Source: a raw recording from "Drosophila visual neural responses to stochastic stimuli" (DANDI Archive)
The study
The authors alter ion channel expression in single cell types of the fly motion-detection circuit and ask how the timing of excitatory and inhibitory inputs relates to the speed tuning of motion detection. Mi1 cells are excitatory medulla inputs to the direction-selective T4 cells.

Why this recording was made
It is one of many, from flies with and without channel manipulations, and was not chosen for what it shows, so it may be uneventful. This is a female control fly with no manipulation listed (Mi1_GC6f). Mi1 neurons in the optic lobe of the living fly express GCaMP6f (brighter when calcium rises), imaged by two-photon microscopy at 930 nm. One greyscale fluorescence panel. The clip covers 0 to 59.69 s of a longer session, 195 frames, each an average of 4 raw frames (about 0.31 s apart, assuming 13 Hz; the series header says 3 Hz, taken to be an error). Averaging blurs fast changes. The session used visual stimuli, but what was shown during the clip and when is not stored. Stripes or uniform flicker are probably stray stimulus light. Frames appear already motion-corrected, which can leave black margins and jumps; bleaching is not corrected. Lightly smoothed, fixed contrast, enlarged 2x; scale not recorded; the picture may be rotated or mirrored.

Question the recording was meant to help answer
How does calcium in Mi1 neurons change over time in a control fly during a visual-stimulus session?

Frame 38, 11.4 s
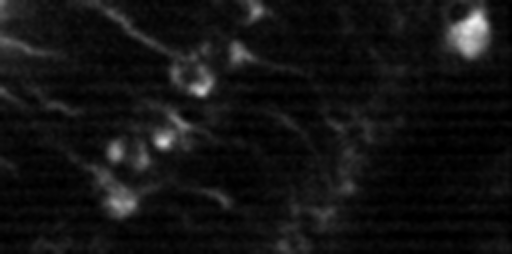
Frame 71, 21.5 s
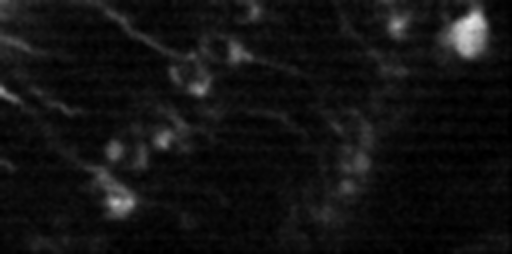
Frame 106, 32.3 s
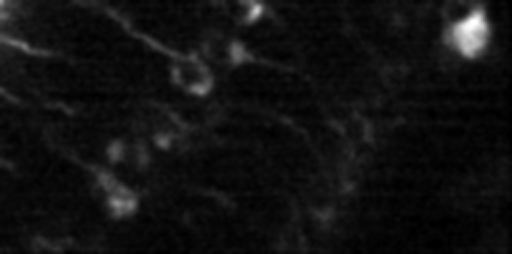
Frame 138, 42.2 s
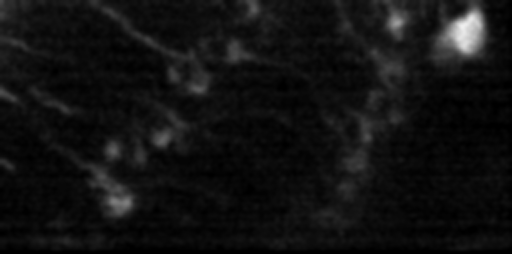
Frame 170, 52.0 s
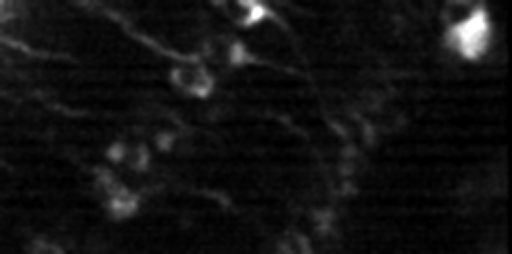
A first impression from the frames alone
The slow transients recur in a similar order, as if activity or focus sweeps along the row of columns. Read together, the slow events are not in random order. The edge soma and the far or middle band tend to come first (3.4, 11.4-11.7, 28.9, 48-51 s). The triangular soma and upper cluster tend to follow (12.6-15, 35.4, 52-53 s). The thin fibre and top patch, then the soma near the large body, come last (4.9 then 7 s; 16.9-20.3 then 22.5 s; 39.1 then 43 s). The last run ends with the cluster at 52.9-57 s. The order is imperfect: the cluster precedes the triangular soma near 12.6-14 s, and at 41-42 s several parts rise almost together. Mi1 is retinotopic, so a stimulus crossing visual space could light neighbouring columns in sequence. A slow back-and-forth drift in depth through tilted tissue could also produce a fixed order and would undermine a calcium reading of many transients, so the pattern matters either way.

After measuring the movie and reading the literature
Slow brightenings in fly neurons, no proven sweep
Parts of a few fly Mi1 visual neurons brighten for several seconds at different times, but in this one-minute clip none of five tests that avoid hand-picked time windows shows a repeating order beyond chance.

What cannot be tested comes first. The stimulus is not stored, there is no z-stack, and this clip is 780 of 10105 raw frames, so neither a visual cause nor a depth cause can be settled. The order test would catch a planted sweep only 64% of the time.

Mi1 neurons carry signals about light increments through the columns of the fly medulla. The slow brightenings are seen: the far band end at 28.9 and 50.8 s, the cluster at 13.2, 41.8 and 54.2 s, the soma near the large body at 7.4, 23.1 and 43.1 s. At all 21 events tested the baseline is 1.7-5.0 times its quiet level.

The places are not separate. Each of five arbor regions follows one of four bright bodies (5 of 5 matched, r 0.85-0.98), with the body 0.6-3.1 s later. Two matches miss significance after correction for 20 pairs, and two arbors share a body, so there may be four cells. The soma that comes last is therefore probably delayed within its own cell.

Between cells, 0 of 5 tests free of hand-picked windows reaches p<0.05 (0.20, 0.54, 0.10-0.67, 0.45, 0.077). Against this, the reader-like windows give p=0.014, the last three runs 0.053, and an overlapping-group test 0.017. A weak order is not excluded. The cluster precedes the mid band in one run, and the mid band is skipped in the last, which does not suit a steady front.

Focus is not excluded either. The fast rhythm grows with the baseline in 20 of 21 events, as focus or greater activity would both give, and image shift correlates with some traces. In favour of calcium, always-visible structures keep their pattern (0.984 or more), and bodies pair with arbors cell by cell. I put calcium at about 0.7.

Averaging four raw frames cannot make multi-second transients, but blurs lags below about 0.3 s. Smoothing over time broadens peaks. Motion correction could leave shifts, clipping flattens the large body and edge soma, and a short excerpt can make a few events look ordered.

Of five other movies, 0 of 4 testable ones shows an order beyond shuffles. One control has three brief sequences in alternating directions, probably a moving stimulus.

The source paper could not be opened. The nearest opened paper, PMC13211874, shows localised Mi1 responses but no such order in the passages read. Nothing new is established.

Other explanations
1. Stimulus crossing visual space, about 0.2 for this clip. For: three sequences in rec_15982821 light two column groups about 0.7-1.5 s apart in alternating directions (38.2 then 39.7 s; 45.5 then 46.8-47.1 s; 54.5-54.8 then 55.4-56.0 s). That stimulus is also unstored, so motion is inferred there too. Against: irregular gaps (0 to about 12 s), changed direction and a skipped mid band in the main clip.

2. Slow depth drift, about 0.2. For: whole-frame slow shift correlates with traces (dx against far end -0.75, mid band +0.72), and the fast rhythm grows with the baseline in 20 of 21 events (the exception is fan at 18.2 s). Focus change would do this, though greater activity could too. At the far end base x2.14 and x2.43 goes with rhythm x1.85 and x1.73. This corrects my earlier envelope reading (ratio 1.00), which is not evidence against focus. Rhythm gains at the soma and fan are unreliable because their quiet rhythm is near zero. Against: ring and big-blob patterns stay correlated at 0.984 or more with their mean; bodies pair with arbors cell by cell; anti-diagonal recurrence expected from an out-and-back drift was not raised (p=0.79). Shift estimates differ in sign between subregions, so they are not clean.

3. Endogenous wave across columns, under 0.05: no test here separates it from the stimulus.

4. Stray light, saturation or bleaching, under 0.05. Stripes do not follow the ring (|r| 0.1 or less). Saturation is zero in cluster, far end, triangle and soma regions, but reaches 60% of the body core and 22% of the edge soma, with over 5% of pixels clipped in 38 and 10 frames; those peaks may be flattened.

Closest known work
Nearest opened: PMC13211874 (passages). Same: Mi1, GCaMP6f, two-photon, visual flashes and noise bars, with a transient then sustained ON response and a localised receptive field. Different: no slow order across neighbouring Mi1 cells in the passages read. What is left as new after it: nothing established, because the order is not above chance.
PMC10256145 (passages): Mi1 in M10, local steps and noise; trial-based responses.
PMC6664352 (passages): slower calcium in cell bodies, mostly cortical neurons; bears on the body lag.
PMC6079023 (passages): Mi1 calcium falls on L1 activation; no sequence.
PMC5435463 (not opened, search abstract only): T4 input wiring including Mi1.

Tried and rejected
- Six overlapping groups, half-split p=0.017 and direction p=0.018: groups share signal, lags saturate at 8 s, order taken from the same data.
- Hand-picked windows p=0.014: not kept across windows.
- First slope test in other2 and main: wrong array axis, void; repeated in a check.
- Far-end rhythm as evidence against focus: overturned by per-event regression.
- Column anticorrelation as a sign of patterned drive: p=0.107 in main, though beyond shuffles in rec_15982441.
- Stripes as a stimulus clock: no relation.

